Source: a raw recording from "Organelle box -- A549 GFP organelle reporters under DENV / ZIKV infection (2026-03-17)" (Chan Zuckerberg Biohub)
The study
Live A549 human lung adenocarcinoma cells, each well carrying one GFP-tagged organelle marker (NPM1, H2BC21, ACTB, SLC3A2 or G3BP1), were imaged in 3D every 6 h on a spinning-disk confocal. Conditions were dengue virus, Zika virus and two uninfected control wells.

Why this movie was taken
It is one of 9 ACTB fields from dengue well C3, in a collection made to follow organelle reporters and cell morphology over infection; it was not chosen for what it shows. Left: GFP-tagged ACTB (actin cytoskeleton marker), a maximum projection that may not span the whole cell depth, gamma 0.7, brightest parts may saturate. Right: label-free phase reconstructed from brightfield, one plane. No channel reports which cells are infected. Five frames at 0, 6, 12, 18 and 24 h after the first; filming began a few hours after virus was added, dose not given. Scale 0.353 µm per pixel. Contrast is fixed across movies; bleaching, drift and focus are uncorrected. Cells can move, divide or detach unseen between frames, and fields of one well may overlap.

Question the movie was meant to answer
Do the GFP-ACTB signal, cell shape, cell number or phase appearance change over 24 h in a dengue-exposed well, and if so, in which cells and when?

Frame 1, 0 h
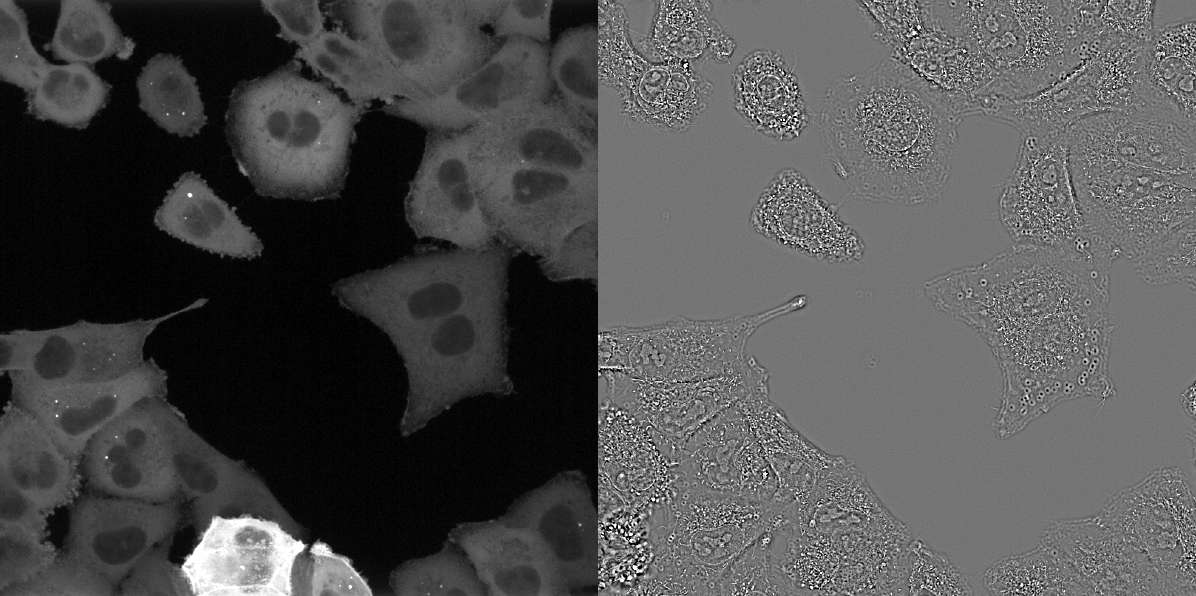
A549 cells are lung carcinoma epithelial cells that spread, crawl and form loose sheets by polymerising actin at their edges and linking it to adhesions and cell contacts. GFP-ACTB reports both free actin monomers and filaments. Dengue virus is known to enter by endocytosis and replicate on ER membranes, with progeny and cell damage usually appearing over the following day or more, so this series asks whether infection eventually alters actin, shape or survival.

A few hours after virus addition, the cells look attached and mostly well spread, in islands around open substrate. Most GFP-ACTB is diffuse in the cytoplasm and lower in the nuclei, suggesting a large soluble pool, though thin filaments may be hidden by this haze. Small spikes and ruffles stud many margins, and one cell of the left island extends a long process into the gap, either exploring or left by retraction. Several cells, including the large concave-edged one beside the gap, appear binucleate; its phase-visible vesicles are unidentified. One cell at the lower edge carries far more GFP-ACTB, with a strong cortex and bundles, probably from higher reporter expression. Scattered puncta may be actin clusters or aggregates. None of this identifies an infected cell; this is the baseline.

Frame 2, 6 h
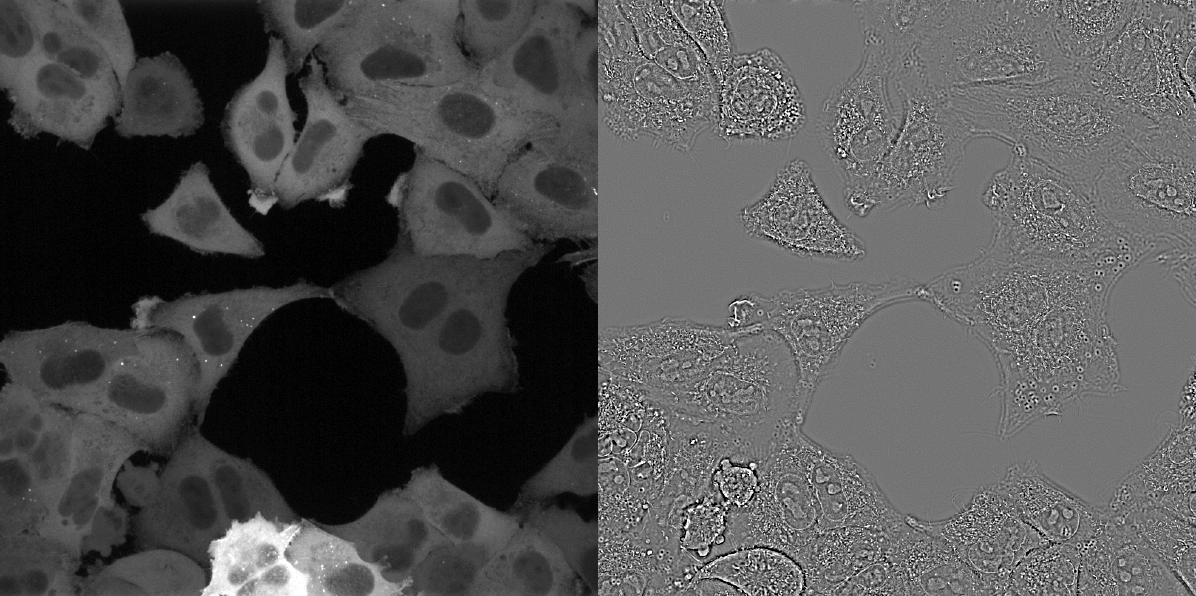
The cells are still actively crawling and remodelling contacts. A spindly cell carrying GFP-ACTB puncta now spans from the left island to a corner of the large binucleate cell. If it is the owner of the earlier process, that extension was probably exploratory. Together with cells advancing from below, it almost encloses the gap. The smooth inward-curving edges suggest tension held between anchored corners, probably by cortical actomyosin, while ruffles elsewhere mark likely sites of protrusion.

Where the broad binucleate cell sat near the top, two narrower cells now lie side by side with ruffled tips; division or a neighbour's arrival could explain this. In the lower-left island, two rounded, blebbed cells touch, conspicuous in phase and only dim in GFP-ACTB. They could be dying, or daughters respreading after division; similar touching blebbed pairs occur in an uninfected well. Beside them, a cell cut by the frame edge has rounded up with a smooth phase-bright rim and no clear GFP-ACTB-poor nucleus, so it may be in mitosis. The strong GFP-ACTB signal at the lower edge now clearly belongs to two cells sharing a straight border.

GFP-ACTB otherwise stays mostly diffuse, and the large binucleate cell keeps its nuclei, vesicles and shape. Nothing here ties these changes to dengue.

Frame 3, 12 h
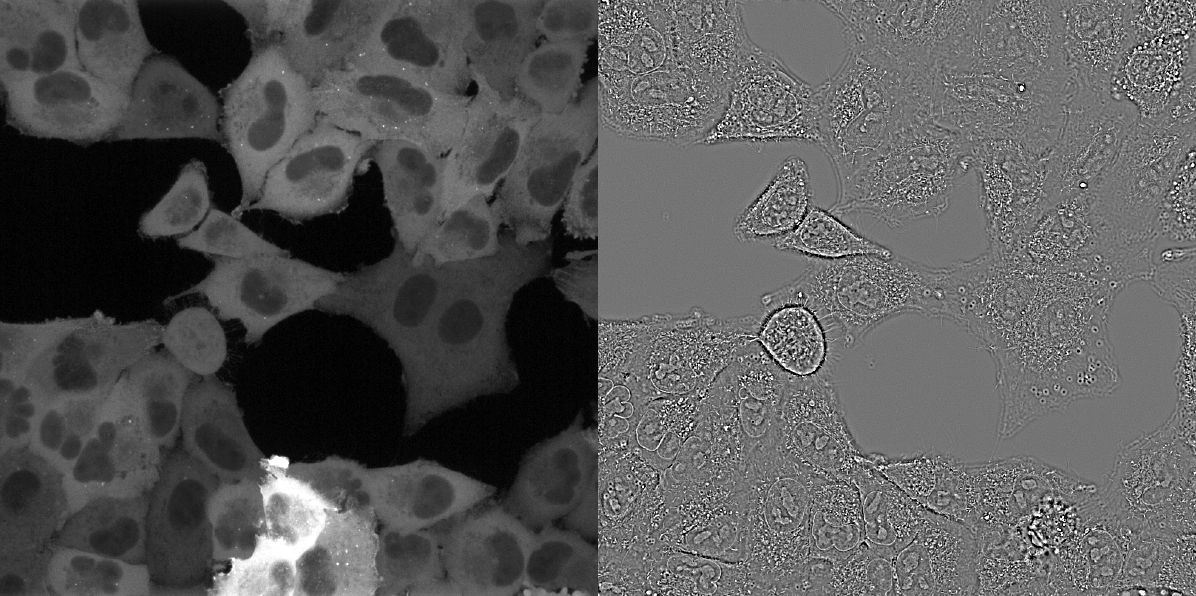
The population is still proliferating and spreading, with no field-wide actin collapse. Beside the gap, one cell has rounded smoothly, and its GFP-ACTB no longer spares a clear nucleus, as expected once the nuclear envelope breaks down. Fine radial retraction fibres still tether it to its former footprint, so this is probably mitosis rather than virus-induced rounding. Where a lone triangular cell sat, two smaller, phase-thick cells now touch, probably its daughters.

The bridge to the large binucleate cell persists with a broader attachment and far fewer puncta, if it is the same cell; the rounded cell lies where the spindly cell's rear was, so either could be that cell. The upper of the two strongly expressing cells pushes an actin-rich ruffle into the gap's lower margin.

The two blebbed cells are gone and spread cells fill their place, which favours respreading over death, though detachment remains possible. Lobed or multiple nuclei in the left island may reflect faulty divisions; they are just as common in uninfected wells, so they are no sign of dengue. A dark granular clump at lower right, visible in phase with no matching GFP-ACTB body, may be a dead cell's remnant; a similar patch occurs in an uninfected field, so it need not be viral.

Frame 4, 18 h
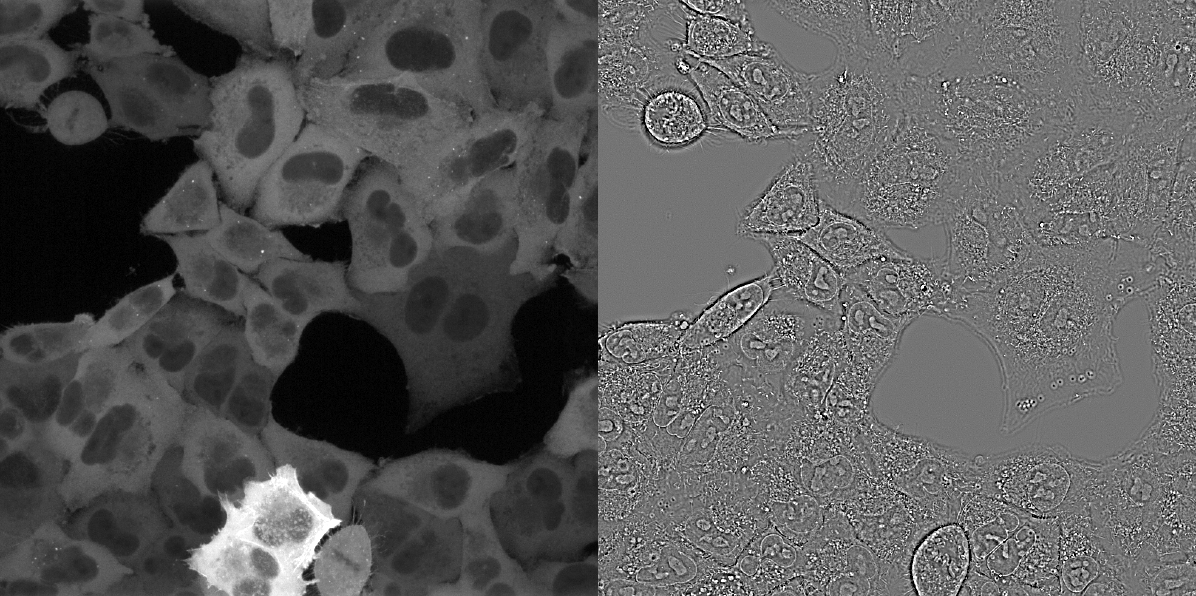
The population is still dividing and knitting its islands together. Two cells have rounded up, one at the upper-left island's edge and one against the strongly expressing cells. In each, a narrow band excluding GFP-ACTB crosses the middle, as expected of chromosomes aligned on a metaphase plate, and retraction fibres mark the former footprint. The second is probably the moderately expressing neighbour seen there earlier.

The earlier rounded cell is gone, which fits a completed mitosis, but its daughters are not certain. Two elongated, phase-bright cells now lie end to end along the left island's margin beside its former site, and several compact cells occupy the bridge; either group could include them. Two dim cells sharing a straight border beside the gap probably descend from the single dim cell there before, whose GFP-ACTB level they match. Division and spreading have widened the bridge and narrowed the gap from the left.

The upper strongly expressing cell has lost its ruffle at the gap and now bears spikes, with puncta over its nucleus as at the start. The granular clump is no longer visible, perhaps detached. The large binucleate cell persists. Nothing yet indicates a dengue-specific effect, though infected cells could still look normal.

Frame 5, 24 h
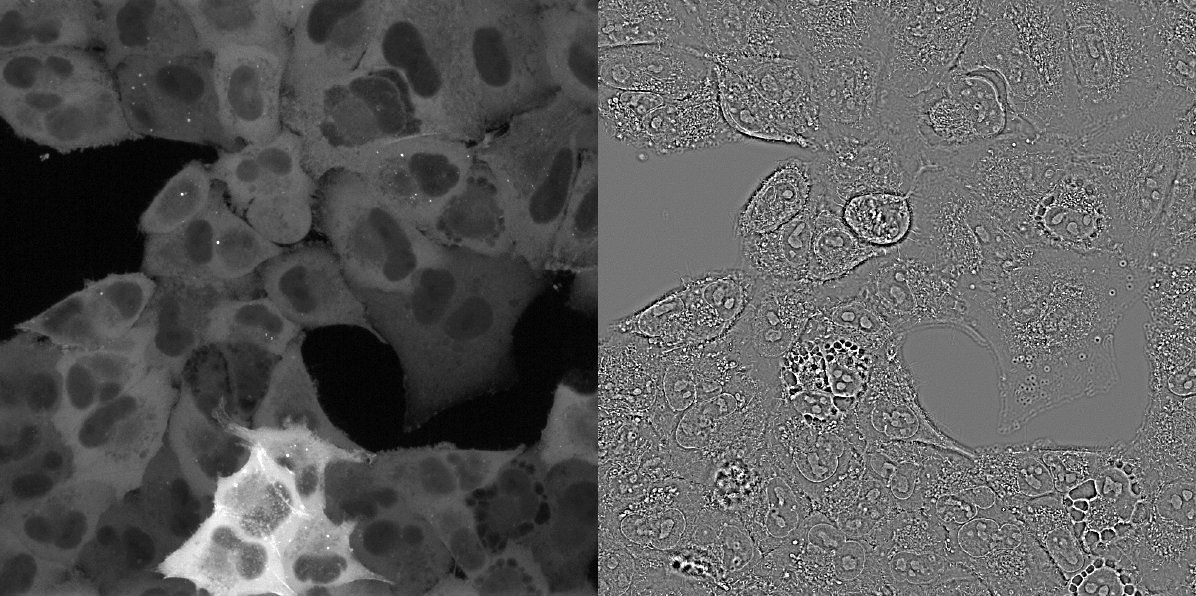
Large vacuoles have appeared around the nuclei of a few cells, the first change that could plausibly be viral. Phase shows them as packed, sharp-walled compartments, mostly about 2 to 8 µm across, ringing the nucleus and the granular cytoplasm beside it. GFP-ACTB is excluded from many, so they are probably swollen membrane-bound organelles rather than actin structures. Both members of the dim pair sharing a straight border, now displaced from the gap, are affected; if they are sisters, they may have inherited the same stress or infection. Two neighbours at lower right and one cell in the upper-right sheet are affected too, and another there has a scalloped GFP-ACTB-poor rim around its nuclear region that may be the same change.

No such rings were seen in three uninfected fields at this time, while another field of this dengue well has a vacuolated cell and a Zika field has several. Zika is known to cause ER-derived vacuoles [PMC6971992], and dengue activates ER-stress pathways in A549 cells by about a day [PMC2045667]. That makes infection a reasonable guess, but swollen endosomes, macropinosomes or non-viral stress could look similar. Two dark granular clumps at lower left lack GFP-ACTB bodies and are more likely debris.

Most neighbours keep normal spreading and diffuse GFP-ACTB. The two mitotic cells are gone; two moderately expressing cells beside the strong expressors, one with frayed actin-rich processes, are probably one's daughters. Another cell has rounded in the bridge, perhaps for mitosis, while spreading has closed the small upper gap and narrowed the main one.

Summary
A549 cells spread by pushing actin-rich ruffles and spikes outward, hold their shape with cortical tension and adhesions, and rebuild the cortex to round up for division. GFP-ACTB is mostly diffuse in these cells, so it shows outlines and compartments better than individual filaments.

At 0 h the islands were separate. By 6 h a spindly cell had bridged the left island to a large binucleate cell, enclosing a gap with smooth, probably tensioned edges. At 12 h a cell beside the gap had rounded on retraction fibres, and at 18 h two more had, each with a GFP-ACTB-poor band resembling a metaphase plate. Compact cells, some probably daughters, thickened the bridge and the open substrate shrank.

At 24 h large vacuoles surrounded the nuclei of a few cells, while most neighbours still looked spread and intact. Three uninfected fields showed no such rings, which makes a viral cause plausible but not proven; growth and junction-building dominated the movie.

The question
Partly answered. GFP-ACTB showed no field-wide loss or reorganisation: its typical level stayed flat from 0 to 24 h, as it nearly did in three uninfected fields. Bright cortical bundles stayed mainly in the strong expressors. Shape changed mainly through crawling, spreading and mitotic rounding, clearest at 12 and 18 h, with possible further examples at 6 and 24 h. Cells covered about 54% of the field at 0 h and 85% at 24 h. The uninfected fields went from 47–55% to 85–90%, so dengue exposure did not visibly slow expansion here. Cell number appeared to rise, but lobed nuclei and overlap prevented a reliable count, and movement across the field edge contributes.

Phase appearance changed most clearly at 24 h: a close pair left of the gap, two neighbours at lower right and at least one cell in the upper-right sheet were vacuolated, with matching GFP-ACTB-excluding spaces in several. A vacuolated cell also appeared in another field of this dengue well and several in a Zika field. Each condition is only one or two wells, and without an infection marker neither these cells nor the normal-looking ones can be classed as infected or uninfected. Blebbed pairs, lobed nuclei and granular clumps also occur in uninfected wells and are not signs of infection.

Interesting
First, vacuolation struck a touching pair and two neighbours at lower right while many adjacent cells were spared. Affected neighbours may be sisters sharing an inherited infection or stress, or may reflect local spread. The vacuoles and their absence from the uninfected fields checked are clear; kinship and cause are uncertain. Faster imaging with ER and endolysosomal markers, then staining for dengue NS3 or dsRNA, in both dengue and control wells, would test this.

Second, the large binucleate cell kept two nuclei in every frame and did not visibly divide while others did. It may be a tetraploid cell arrested after failed cytokinesis; A549 cells retain wild-type p53 [PMC6835885], which can enforce such arrest [PMC5287111]. I am fairly sure of its persistence, less of arrest. A cell-cycle reporter, DNA content and p21 staining would help.

Third, the gap closed mainly from the left and below. From 6 to 24 h the left margin advanced about 20–50 µm and the lower margin about 14–35 µm, while the binucleate cell's concave edge moved only about 3 µm or less. That edge may be a strongly anchored contractile arc. The asymmetry is clear, the mechanism a guess. Myosin and paxillin imaging, with laser cutting or blebbistatin, could test it.

